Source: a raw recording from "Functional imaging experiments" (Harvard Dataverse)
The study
Two-photon imaging of one mushroom body output neuron type (MBON03, MBON04 or MBON22) in each of 27 tethered Drosophila, in five 5-minute trials: alone, second fly out of sight, second fly just let in, and 1 h and 2 h later.

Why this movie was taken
It is trial 5 of one adult female, head-fixed on an air-supported ball, with a second fly in the arena for 2 h; trial 1 (alone) is the control. Group housing is inferred from the label "gro". Neurites of MBON04 (MBON-beta'2mp-bilateral) express both markers. Three panels show one field: top, GCaMP6s (green, calcium); middle, GCaMP6s dF/F (black 0 or less, through purple and orange, to pale yellow 2.5 or more; F0 is each pixel's 20th percentile, dim pixels damped); bottom, tdTomato (magenta, calcium-insensitive). Single plane, 0.311 µm/pixel, orientation unknown. 300 frames, 1.00 s apart, each the mean of 8 raw frames; aligned on tdTomato and smoothed, exposed edges filled by reflection. No timed stimulus; walking and encounters are not shown. Focal drift, deformation and bleaching are uncorrected, so changes shared with tdTomato may not be calcium. The authors excluded the first minute because scan onset may affect fluorescence. Not chosen for its content; may be uneventful.

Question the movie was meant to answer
Does MBON04 calcium change during the trial, when and where, and does tdTomato change with it?

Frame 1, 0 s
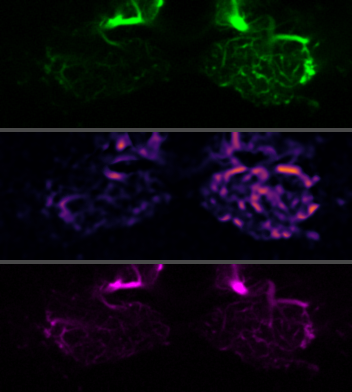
MBON04 is a mushroom body output neuron, and here its fine, net-like neurites fill two arbors, one on each side of the midline, joined to thicker trunks. In other work, neurons of this type read cholinergic Kenyon cell axons in the β'2 compartment, where dopamine adjusts those synapses with experience, and they send glutamatergic output that helps bias approach or avoidance [PMC4273436]. Excitation opens calcium channels, so GCaMP6s brightens and fades over about a second or more; tdTomato marks only the neurites' presence in the plane. The trial asks whether this calcium changes after 2 h with another fly.

At the start, calcium is raised in both arbors, although only one looks active. One side shows bright GCaMP6s in its mesh, outer rim and feeding branch, with dF/F raised through much of the arbor, while the other is dim and only slightly raised. Yet each arbor's mean GCaMP6s is about 16 to 20% above its own trial median; dF/F looks one-sided largely because dim pixels are damped. tdTomato is comparable on the two sides, and this fly has the same three- to fourfold difference in GCaMP6s relative to tdTomato when alone. The asymmetry is therefore a standing one, from sensor level, resting calcium or depth, rather than one-sided input. The thickest trunks are bright in both markers but show little dF/F, so their brightness mainly reflects dense, partly saturated label. Scan onset could still contribute to the raised start.

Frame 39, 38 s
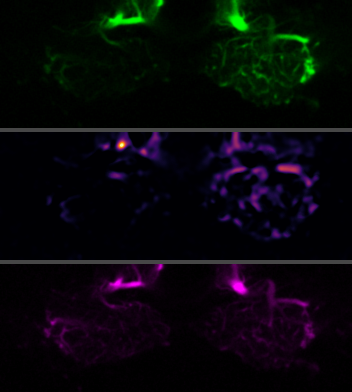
MBON04 calcium probably rises briefly and then subsides in both arbors, with scan onset a likely contributor. Mean GCaMP6s peaks at 2 to 3 s, about 1.5 to 1.6 times each arbor's trial median, and is back near that median by about 22 s. The dimmer arbor changes as much in proportion as the brighter one, although its dF/F is damped. Shared timing suits a neuron type that innervates both sides, or common Kenyon cell input, with calcium pumps then clearing the load. However, tdTomato also falls by 10 to 14% over the first 25 s, and this fly shows a similar early GCaMP6s decline when alone, so the event says little about company.

At 8 s the brain also shifts: tdTomato shows a neurite looping round the brighter arbor, so the intense dF/F streaks there trace displaced neurites rather than the calcium peak. From about 21 s the brain rocks roughly every 6 s. The streaks on the trunk and feeding branch return at each swing, as at 28 and 34 s, while the arbor-wide signal stays low. The patchy dF/F at 38 s belongs to this rocking rather than to renewed firing.

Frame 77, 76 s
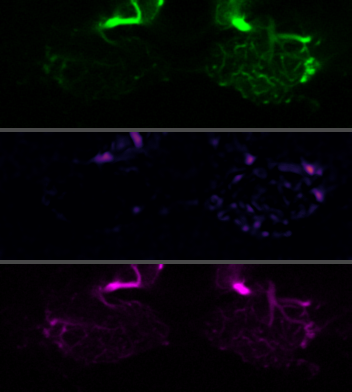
MBON04 probably has a brief calcium rise in both arbors near 67 s, while most of the streaky change comes from the brain moving through the plane. Until about 62 s mean GCaMP6s stays low. Between 62 and 67 s it climbs by about a quarter in the brighter arbor and by over two fifths in the opposite one, then subsides by 69 s, while tdTomato changes by only 2 to 3%. At 67 s both arbors also exceed earlier moments when tdTomato showed a similar plane, so displacement explains this poorly. Shared Kenyon cell input followed by calcium clearance would fit.

The short streaks on the trunk, feeding branch and rim do not climb steadily. They brighten and fade about every 6 s, as at 40, 51 and 63 s, each time with tdTomato, so they follow rocking depth. By 76 s the brain has swung the other way: tdTomato shows a forked branch running into the brighter arbor and a curved segment joining the opposite trunk. A calcium-insensitive marker cannot gain branches through firing. Mean GCaMP6s has fallen in both arbors by then, more in the opposite one, although tdTomato's level is almost unchanged, so calcium is probably low. The rocking's speed and reversals fit the fly's own movements better than slow drift.

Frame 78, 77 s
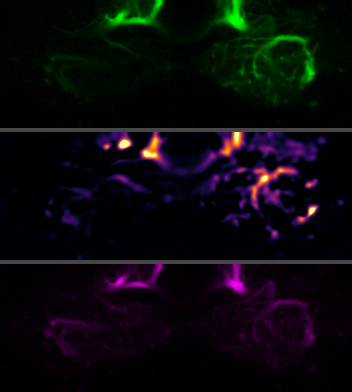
The brain probably jolts to a different depth within this second, and the plane cuts through another part of MBON04; I see no clear calcium event. tdTomato is rearranged as much as GCaMP6s: the forked branch in the brighter arbor gives way to a curved neurite looping round it, and both trunks take on new outlines. Neurites cannot regrow in a second, so a movement by the fly, such as a leg push or proboscis extension, is a likely but unseen cause.

dF/F leaps to the top of its range along exactly these newly exposed trunks and branches, where the usual plane holds little label and F0 is low, while much of the mesh stays dark. A calcium rise accompanying the movement could be hidden underneath.

The new plane also reveals a faint arc linking the two trunks across the midline, probably MBON04's crossing neurites. Such a bridge would fit its bilateral wiring, but its dF/F is not evidence of a signal passing between sides.

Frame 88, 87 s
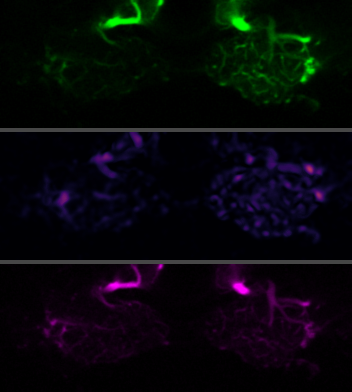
MBON04 has a calcium rise in both arbors just as the brain recovers from its jolt. By 78 to 79 s the looping neurite has gone and tdTomato shows nearly its usual branches, yet mean GCaMP6s keeps climbing. It peaks at 80 to 81 s, about 60% above its level during the jolt in the opposite arbor and about 8% above in the brighter one, while tdTomato returns to its level before the jolt and then holds nearly still. The same rise appears when frames with closely similar tdTomato are compared, so plane position explains little of it. The shared timing favours common drive, such as Kenyon cell or dopaminergic input accompanying whatever the fly did. In other work, activating PAM dopamine neurons raises calcium in the dendrites of MBON04 and its sister types [PMC4637407], but no such input is visible here.

Calcium then clears over several seconds: both arbors are falling by 84 s. Between 85 and 87 s a smaller shift brings back the forked branch and the curved segment by the opposite trunk, and the remaining streaks vanish with it, so those mostly trace displaced neurites. At 87 s a weak, even dF/F fills the brighter mesh, and the opposite arbor is still about 9% above its trial median, so calcium has not fully returned to its lowest level.

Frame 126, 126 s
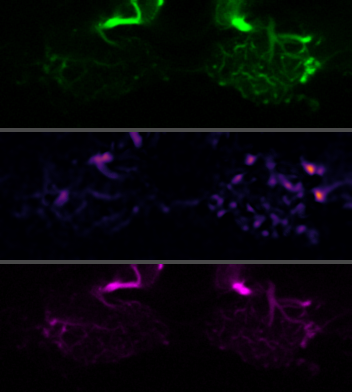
MBON04 calcium dips and then rises in both arbors, more than once. Mean GCaMP6s sinks by 100 s to about 84% of its trial median in the brighter arbor and 72% in the opposite one. It recovers partly near 104 s, dips again at 108 to 109 s, and from 112 to 118 s reaches about 10 to 15% above median in the brighter arbor and up to 20% above in the opposite one. The opposite arbor then drops sharply to 77% by 121 s, with a smaller fall in the brighter arbor, and recovers to about 110% by 124 s. tdTomato varies by only a few per cent, so plane shifts explain these arbor-wide changes poorly. Fluctuating Kenyon cell input is a likely but unseen drive, with calcium clearance producing the falls. The opposite arbor takes part fully; its rise looks slight in dF/F because dim pixels are damped.

Rocking continues on top: bright rim spots come and go near 96, 102, 109 and 125 s as the plane swings. The spots, dark gaps and faint midline strand at 126 s, with a small hooked neurite below the arbor that changes outline in tdTomato too, therefore suggest renewed slight brain movement rather than local firing.

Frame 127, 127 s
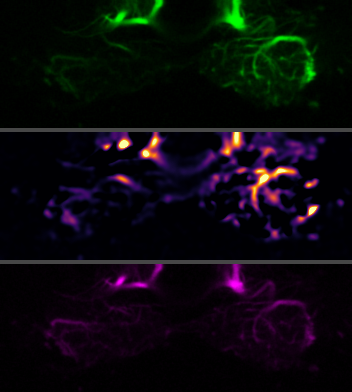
The brain has probably jolted again, carrying MBON04 to much the same depth as at 77 s; I see no separable calcium event. tdTomato changes as much as GCaMP6s: within a second the upright, forked branch in the brighter arbor is replaced by the curved neurite looping round it, and both trunks take on new outlines. The return of this loop 50 s later suggests a repeated, stereotyped displacement, perhaps the same unseen action by the fly, rather than slow drift.

dF/F saturates on the trunks and the upper part of the loop, where the usual plane holds little label, while gaps across the lower mesh stay dark. That argues against a strong arbor-wide calcium rise, though a smaller one could be hidden.

An arc joins the trunks again, and a lower, fainter strand runs between the arbors' inner edges. Both are probably crossing neurites, and the lower strand's faint presence at 126 s fits the slight movement I suspected then.

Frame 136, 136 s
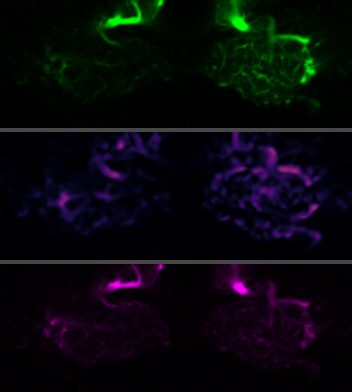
MBON04 calcium is raised in both arbors as the brain returns from the jolt. By 129 s the midline arc and looping neurite are gone and tdTomato shows the upright, forked branch again, so the brain recovers most of its position within two seconds, much as after the 77 s jolt. Elastic return once the fly stops moving is a likely but unseen cause.

The opposite arbor's mean GCaMP6s is about 20% above its trial median at 128 s and stays at least 10% above through 136 s. From 130 to 135 s calcium climbs further, by about 15% in the brighter arbor and 10% in the opposite one, while tdTomato holds within a few per cent. That favours rising calcium, perhaps from renewed Kenyon cell input. dF/F strengthens unevenly, in the feeding branch, inner mesh and rim, because a residual, still rocking depth offset shapes the map.

By 136 s the streaks weaken and a fainter, more even dF/F fills the brighter mesh. A small plane shift probably explains the changed pattern, while mean GCaMP6s is just beginning to fall in both arbors, consistent with the start of calcium clearance.

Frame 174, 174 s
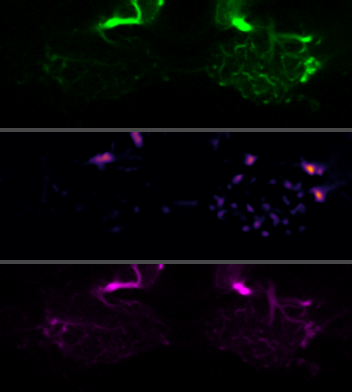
MBON04 drops within a few seconds to a low calcium level in both arbors and stays there until about 174 s, the longest quiet period so far. Between 136 and 142 s mean GCaMP6s falls by about 22% in the brighter arbor and 30% in the opposite one, while tdTomato changes by only a few per cent. Calcium extrusion after input wanes would explain this. The level then averages about 13 to 18% below each arbor's trial median for over half a minute, with only small ripples. Sustained loss of excitation, or added inhibition, could hold the neuron here; a change in the fly's arousal or walking is possible, but behaviour is not shown.

The brain keeps rocking about every 6 s throughout this quiet period. Near 140, 146, 152, 157, 163 and 167 to 170 s, dF/F becomes isolated spots on the rim, mesh and trunk with a faint midline strand, and tdTomato gains an oblique branch and a two-lobed trunk. Between swings, as at 149 s, only faint residue remains. Because the arbor-wide signal hardly changes as the spots come and go, they trace displaced neurites rather than firing.

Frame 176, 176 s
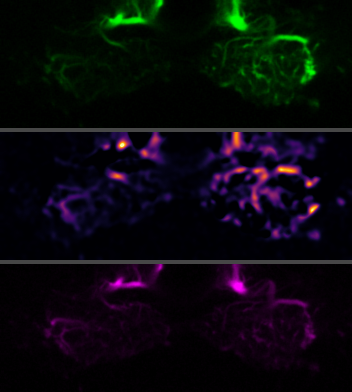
MBON04 calcium rises in both arbors as the brain jolts again. Mean GCaMP6s climbs between 174 and 176 s by nearly a fifth in the brighter arbor and by over two fifths in the opposite one, without a matching change in tdTomato, ending the quiet period. The rise is already under way at 175 s, when tdTomato is near its usual position and the isolated dF/F spots have vanished, although that second may average two positions. Input linked to the fly's movement is a plausible drive, because calcium and displacement begin within about a second of each other, but neither the input nor the movement is visible.

By 176 s tdTomato has lost the oblique branch and upright stem; the feeding branch now arches into the outer rim, a thin curved neurite extends toward the midline, and both trunks change outline, approaching the depth seen at 77 and 127 s. The strongest dF/F follows these newly exposed neurites and so reports depth; the diffuse rise in the opposite arbor is the better sign of calcium. The loop is less complete than in earlier jolts, suggesting a smaller displacement. Three shifts about 50 s apart suggest a recurring cause, perhaps rhythmic body movement, though an instrument cycle is possible.

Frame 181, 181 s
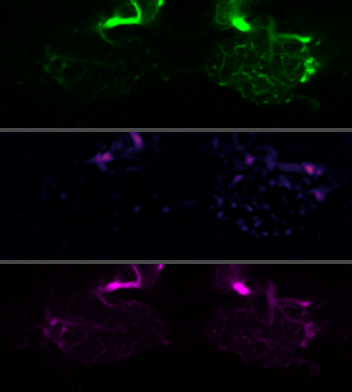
MBON04's calcium rise peaks at about 177 s and clears over the next few seconds in both arbors. By 177 s tdTomato has regained the upright stem, so most of the brain's displacement reverses within a second, yet mean GCaMP6s is still climbing, to about 14% above the trial median in the brighter arbor and 22% above in the opposite one. From 177 to 181 s it falls by about a fifth and a third, back near the earlier quiet level, while tdTomato changes much less. Calcium pumps removing a shared load would fit this fall over several seconds. The peak coming after the brain has returned argues that the rise seen during the jolt was not only a change of plane.

Within the map, dF/F loses its strongest streaks first and spreads faintly into the gaps, then breaks into scattered specks as the opposite arbor becomes nearly silent. The faint midline strand and rim spots at 181 s resemble those at 126 s, so rocking at a slightly offset depth continues, but the arbors are dimmer now than then, which suggests lower calcium.

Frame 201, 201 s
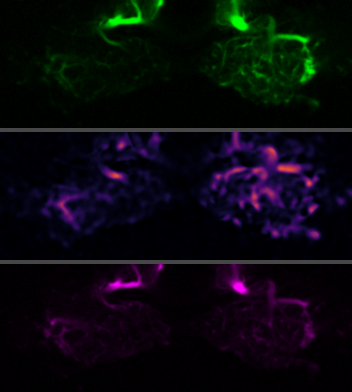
MBON04 carries fluctuating calcium rises in both arbors, climbing well above the quiet level. From 182 to 192 s mean GCaMP6s increases by about a third in the brighter arbor and by over half in the opposite one. It then dips near 194 s, rises again at 196 to 198 s, dips at 199 s and returns by 201 s to about 14% and 25% above the trial medians. tdTomato shows no matching brightening, so shared or coordinated Kenyon cell input is plausible, with calcium clearance between rises. The opposite arbor changes at least as much in proportion; its dF/F stays lower because dim pixels are damped. In the connectome MBON04 also receives axo-axonal synapses from MBON01 [PMC7909955], so other output neurons could shape these swings too.

The brain continues to rock: by 184 s tdTomato has lost the oblique arm of the fork in the brighter arbor, and dF/F changes from specks to streaks along the trunk, feeding branch and inner mesh. At 191 and 201 s dF/F sharpens on a forked neurite at the opposite arbor's outer side, also visible in tdTomato at 201 s. Displacement therefore exaggerates the brightest streaks, but it explains little of the arbor-wide rises.

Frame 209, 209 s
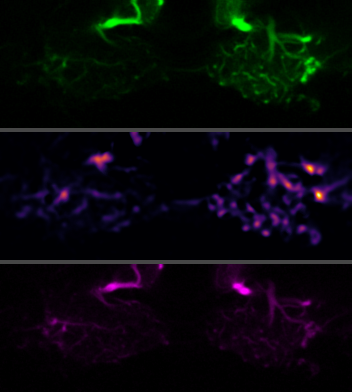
MBON04 calcium stays raised in both arbors while the brain rocks between two depths. Mean GCaMP6s remains about 7 to 17% above the trial median in the brighter arbor. In the opposite arbor it peaks at 202 s, about a third above median, dips to about 106% at 205 s and recovers to about 118% by 207 s. The dip and recovery could reflect input that pauses and returns, with pumps clearing calcium between.

The shape of the dF/F map follows depth instead. Between 202 and 204 s the streaks seen at 201 s collapse, and by 206 s tdTomato's fork is clear again in the brighter arbor, while dF/F condenses into spots on the rim and lower mesh. At 208 s the brain swings partly back: the fork fades and the spots disperse. By 209 s both return, with the spots stronger although the arbor-wide signal is little changed. The faint midline strand comes and goes with this position, so it marks a crossing neurite entering the plane, not a signal passing between sides. Such quick reversals suit muscle-driven movement, perhaps of the proboscis or gut, although none is visible.

At 204 and 208 s, between the two positions, a weak, even dF/F fills the brighter mesh. Averaging across depths probably smooths this map, but calcium is raised as well.

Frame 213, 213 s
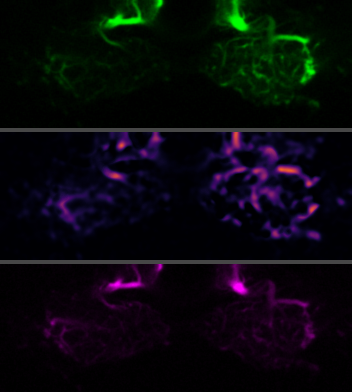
MBON04 calcium dips and recovers in both arbors, most clearly opposite, as the brain swings toward the depth seen around 201 s. Mean GCaMP6s in the opposite arbor falls from about 115% of its trial median at 209 s to 94% at 211 s and is back to 118% by 213 s; the brighter arbor eases from 110% to 98% by 212 s and begins to recover. A brief pause in shared input, followed by its return, would fit. The opposite arbor's strongest dF/F at 213 s traces a bent neurite also exposed in tdTomato, so displacement adds to the map, but the arbor-wide rise is larger than depth changes usually produce here.

The swing itself takes about two seconds. After holding at 210 s, the brain passes through an intermediate position at 211 s, where the rim spots fade, the midline strand nearly vanishes and weak dF/F fills the brighter mesh, carrying traces of both the old spots and the coming streaks, as depth averaging would. By 212 s tdTomato has lost the oblique arm of the fork, the feeding branch runs unbroken to the outer rim, and the two-lobed trunk has merged below a newly visible stem. dF/F now follows these structures.

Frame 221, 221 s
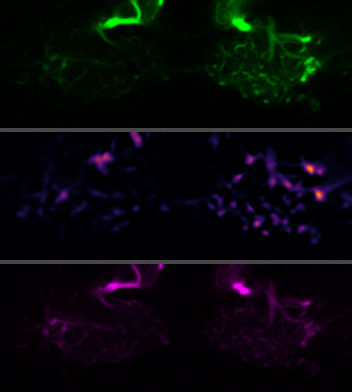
The brain keeps rocking between the same two depths, and MBON04 shows at most a small fall in calcium. The streaks along its trunk and feeding branch weaken at 214 s and dissolve into weak, even dF/F across the brighter mesh by 216 to 217 s. They return at 218 s, then give way again at 220 s, and by 221 s isolated spots replace them. tdTomato now shows the clear fork and two-lobed trunk, and the faint midline strand is back. This rapid reversal suggests muscle-driven movement more than slow drift, though the muscle is unseen.

Comparing matching positions separates calcium from depth better. The maps at 217 and 220 s are nearly the same, so calcium in the mesh probably barely changes between them. At 218 s the streaks repeat the 213 s pattern but are weaker, and the opposite arbor is dimmer too. Calcium clearance on both sides could contribute, as could a smaller displacement. The spots at 221 s are therefore poor evidence of local firing.

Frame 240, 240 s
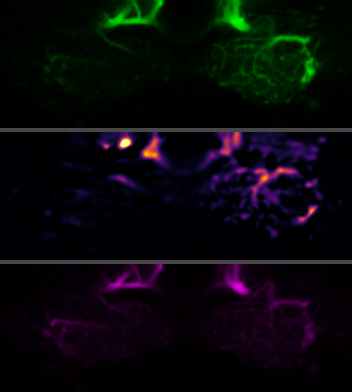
MBON04 has a calcium rise in both arbors near 227 to 228 s, among the best-supported in this trial. It follows an abrupt trough: at 223 to 224 s dF/F is nearly absent and mean GCaMP6s falls to about three quarters of its trial median in both arbors. tdTomato also dips, by 6 to 7%, and GCaMP6s drops by a fifth within one second, fast for this sensor, so a brief optical or plane change probably deepens a real fall.

The rise that follows stands more firmly. By 228 s mean GCaMP6s reaches about 18% above median in the brighter arbor and 26 to 30% above in the opposite one. When the two-lobed trunk and rim spots return at 232 to 233 s, tdTomato is almost the same, yet GCaMP6s is about 15% lower in the brighter arbor and a quarter lower opposite. Shared Kenyon cell input followed by calcium clearance would fit. By 236 s both arbors are low again. The rim spots recur near 227, 233 and 239 s with the rocking, whatever the mesh is doing, so they mark depth rather than local firing.

By 240 s the brain has jolted again: tdTomato's trunks branch anew, the feeding branch arches to the rim, and dF/F follows them while the opposite mesh stays mostly dark. It comes 64 s after the last jolt, which weakens my 50 s rhythm.

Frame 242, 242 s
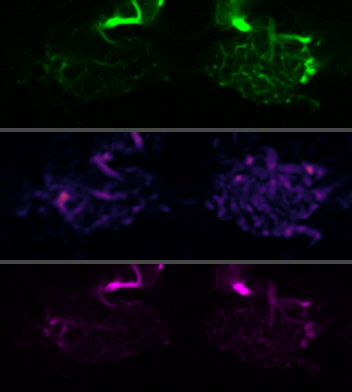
MBON04 has a calcium rise in both arbors that begins during the jolt and is still present when the brain snaps back. Mean GCaMP6s in the opposite arbor goes from about 90% of its trial median at 240 s to 114% at 241 s and 127% at 242 s; the brighter arbor goes from about 101% to 110%. tdTomato gains only about 5 to 7% over the same two seconds, so returning neurites explain a minor part. Movement-linked Kenyon cell or dopaminergic input could raise calcium this way; in other flies, walking raises activity across the brain, whereas grooming activates only ventral regions [PMC10168698].

At 241 s the displacement slightly deepens: tdTomato's feeding branch bends further into the loop, the midline arc strengthens in dF/F, and the existing streaks brighten, all of which follow depth. Within the next second the brain returns. tdTomato regains the upright fork and compact trunks, and the arc disappears, which fits elastic return when an unseen muscle relaxes.

Weak dF/F now fills the whole brighter mesh and much of the opposite arbor, and tdTomato's crisp branches argue against averaging of two depths. The strongest opposite spot and the hooked neurite below the brighter arbor also appear in tdTomato, so a small residual displacement shapes the map.

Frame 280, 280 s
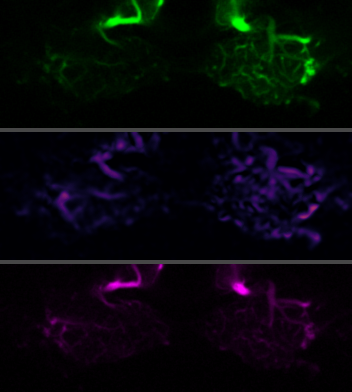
MBON04 has two long calcium rises in both arbors, near 245 to 252 s and 260 to 268 s, while the brain keeps rocking between its two usual depths. In the first, mean GCaMP6s reaches about 20% above the trial median in the brighter arbor, its highest since the opening decline, and 30% above opposite at 248 to 249 s. Both are back near or just below median by 254 s. In the second, the opposite arbor stays 15 to 28% above median and the brighter arbor mostly about 10% above, before easing by 272 s. Both arbors are about 10% below median at 275 to 276 s and begin to recover by 280 s. Shared Kenyon cell input lasting several seconds, then calcium clearance, would fit; the rises outlast single rocking cycles.

Position shapes the map but not these levels. At 248 s dF/F follows the trunk, feeding branch and inner mesh, and tdTomato's trunk merges below a stem, as in earlier shifts. By 251 to 252 s tdTomato shows the two-lobed position, yet both arbors are still raised; when that position returns at 256 to 258 s they are nearly a fifth dimmer, although the rim spots are as bright or brighter. The spots are therefore poor evidence of calcium, and the arbor-wide signal is better. At 280 s tdTomato is close to its 242 s view, but dF/F is weaker across much of both meshes, which supports raised calcium at 242 s.

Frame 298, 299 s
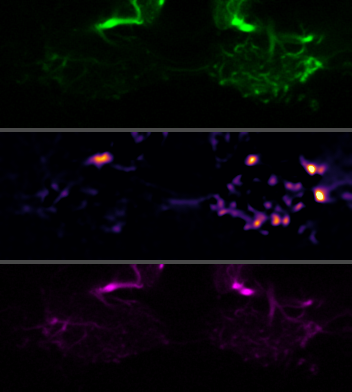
MBON04 calcium declines in both arbors over the last 15 s, more clearly in the opposite one, while the brain keeps rocking. From 281 to 287 s mean GCaMP6s stays about 5 to 15% above the trial medians. By 298 s it is about 98% in the brighter arbor and 87% opposite. At matching two-lobed positions it is 11% and about 20% lower at 298 s than at 287 s, while tdTomato falls only 2 to 4%. Waning input with calcium clearance fits.

By 287 s tdTomato's compact trunk has split into two lobes, the midline strand is back and dF/F condenses into intense spots. These fade at 290 s, return at 293 s, fade at 296 s and return at 299 s, each time with the trunk's shape, so depth explains them better than bursts of firing. They saturate even as the opposite arbor dims, which separates the rocking clearly from calcium.

Overall, calcium in this trial fluctuates by tens of per cent and shifts between sustained levels: it was low from 138 to 174 s and mostly raised from 190 to 222 s. This fly also shows shared fluctuations in both arbors when alone, with roughly half the relative spread, so company cannot be credited from one fly whose trials ran in a fixed order.

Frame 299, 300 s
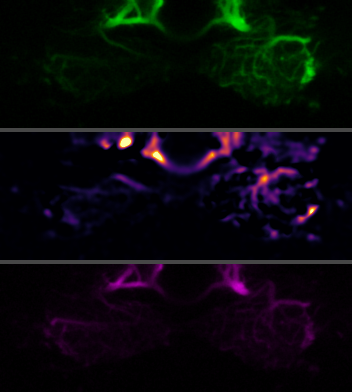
The brain jolts a fifth time as the trial ends, and MBON04 shows no separable calcium event. Within one second tdTomato loses the fork and two-lobed trunk seen at 299 s. The looping neurite and branched trunks of the earlier jolts replace them, and dF/F moves from spots to these newly exposed branches. The opposite arbor's clearest dF/F follows an oblique neurite also faintly present in tdTomato, so it is poor evidence of firing, though a small rise could be hidden.

The upper arc now joins both trunks in GCaMP6s, with its ends and a faint middle in tdTomato, which strengthens the reading of crossing neurites. The lower strand vanishes as the arc appears, so the two probably lie at different depths.

Jolts recur roughly 50 to 65 s apart. This uneven spacing fits a repeated action by the fly better than a fixed instrument cycle, though the action is unseen. The slight final decline in calcium cannot be tested at this depth.

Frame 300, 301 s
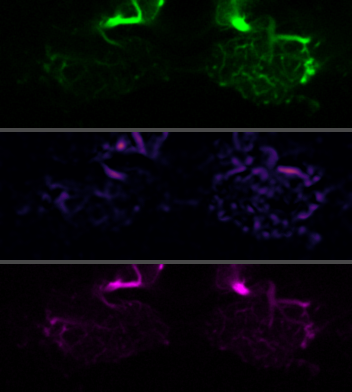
The brain snaps back within a second, and MBON04 shows at most a small calcium rise that the trial ends too soon to test. Mean GCaMP6s in the brighter arbor is about 96% of its trial median, no higher than before the jolt. The opposite arbor is about 10% above its level at 299 s, although tdTomato is slightly lower. This is well below the rise at 242 s, although the speckled dF/F pattern looks similar. A rise like those that followed the jolts at 77, 176 and 240 s could be starting, as would be expected if input to MBON04 accompanies movement, but the 127 s jolt was followed by only a weak one.

tdTomato regains the upright stem in the brighter arbor and compact trunks, while the loop and upper arc disappear. This is about as quick as the recoil at 242 s and fits elastic return after a brief, unseen muscle action. The faint lower midline strand reappears in dF/F as the arc goes, supporting two sets of crossing neurites at different depths. The intense dF/F on the trunks collapses with the displacement, and what remains is strongest on the rim-ward feeding branch and a curved neurite by the opposite trunk, both visible in tdTomato, so a slightly offset depth explains much of it.

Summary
MBON04 is a glutamatergic mushroom body output neuron. In other work, its type reads Kenyon cell axons in β'2, where dopamine tunes synapses with experience, and its group promotes avoidance and wakefulness [PMC4273436, PMC4637407]. Here its neurites fill an arbor on each side of the midline. GCaMP6s reports calcium entry and clearance; tdTomato shows which neurites lie in the plane.

MBON04 calcium fluctuated in both arbors together. After an early decline, probably partly scan onset, rises came near 67, 81, 112 to 118, 128 to 135, 177, 190 to 216, 228, 242 to 252, 260 to 268 and 281 to 289 s. Between 138 and 174 s both arbors stayed low.

The brain also moved. It rocked about every 6 s from roughly 20 s to the end while drifting slowly in depth. Larger jolts near 77, 127, 176, 240 and 300 s exposed similar looping neurites and mostly reversed within one or two seconds.

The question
Yes, calcium changes, in both arbors at once. The two arbors' mean GCaMP6s correlates at 0.86 without a measurable lag, and it varies by about 9% (brighter arbor) and 15% (opposite arbor), against 2 to 3% for tdTomato. From 190 to 222 s it is about 24% and 37% higher than from 138 to 174 s. Frames with similar tdTomato show the same differences, so depth is a poor explanation. The opposite arbor looks quieter in dF/F mainly because dim pixels are damped.

tdTomato does change with the brightest dF/F. Its pattern predicts over 90% of the frame-to-frame change in the spots and streaks, but only about 5 to 15% of the arbor-wide change, so the spots mostly report depth. At 223 to 224 s both markers dip, and that trough is partly optical.

Alone, this fly shows the same kind of shared fluctuations, with a spread of about 5 and 8%. They are larger in the trials with company, but one fly, a fixed trial order and no behaviour cannot link this to company.

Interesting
First, calcium tends to rise with the jolts. Opposite-arbor GCaMP6s rises by about 30% around those at 77, 176 and 240 s but only weakly after 127 s, and the 300 s jolt comes too late. The average rise exceeds that at random times in this trial, but large shifts in this fly's other trials give mixed results. Movement or arousal may drive input to MBON04; walking raises activity across the fly brain [PMC10168698]. My confidence is moderate for the association and low for its cause. Volumetric ratio imaging aligned to behaviour, with Kenyon cells or dopamine neurons silenced, would test it.

Second, the brain rocks about every 6 s and jolts every 50 to 65 s. A stereotyped action, such as proboscis extension or gut contraction, could cause this. I am confident of the displacement but not its cause. Synchronized video of the proboscis, legs and abdomen, with a fixed bead as an instrument control, would test it.

Third, one arbor has three to four times more GCaMP6s relative to tdTomato, here and in the three other trials compared, including alone. This standing asymmetry is clear; unequal sensor level, resting calcium or optical access could explain it. Remounting and calcium-saturated calibration would separate these.

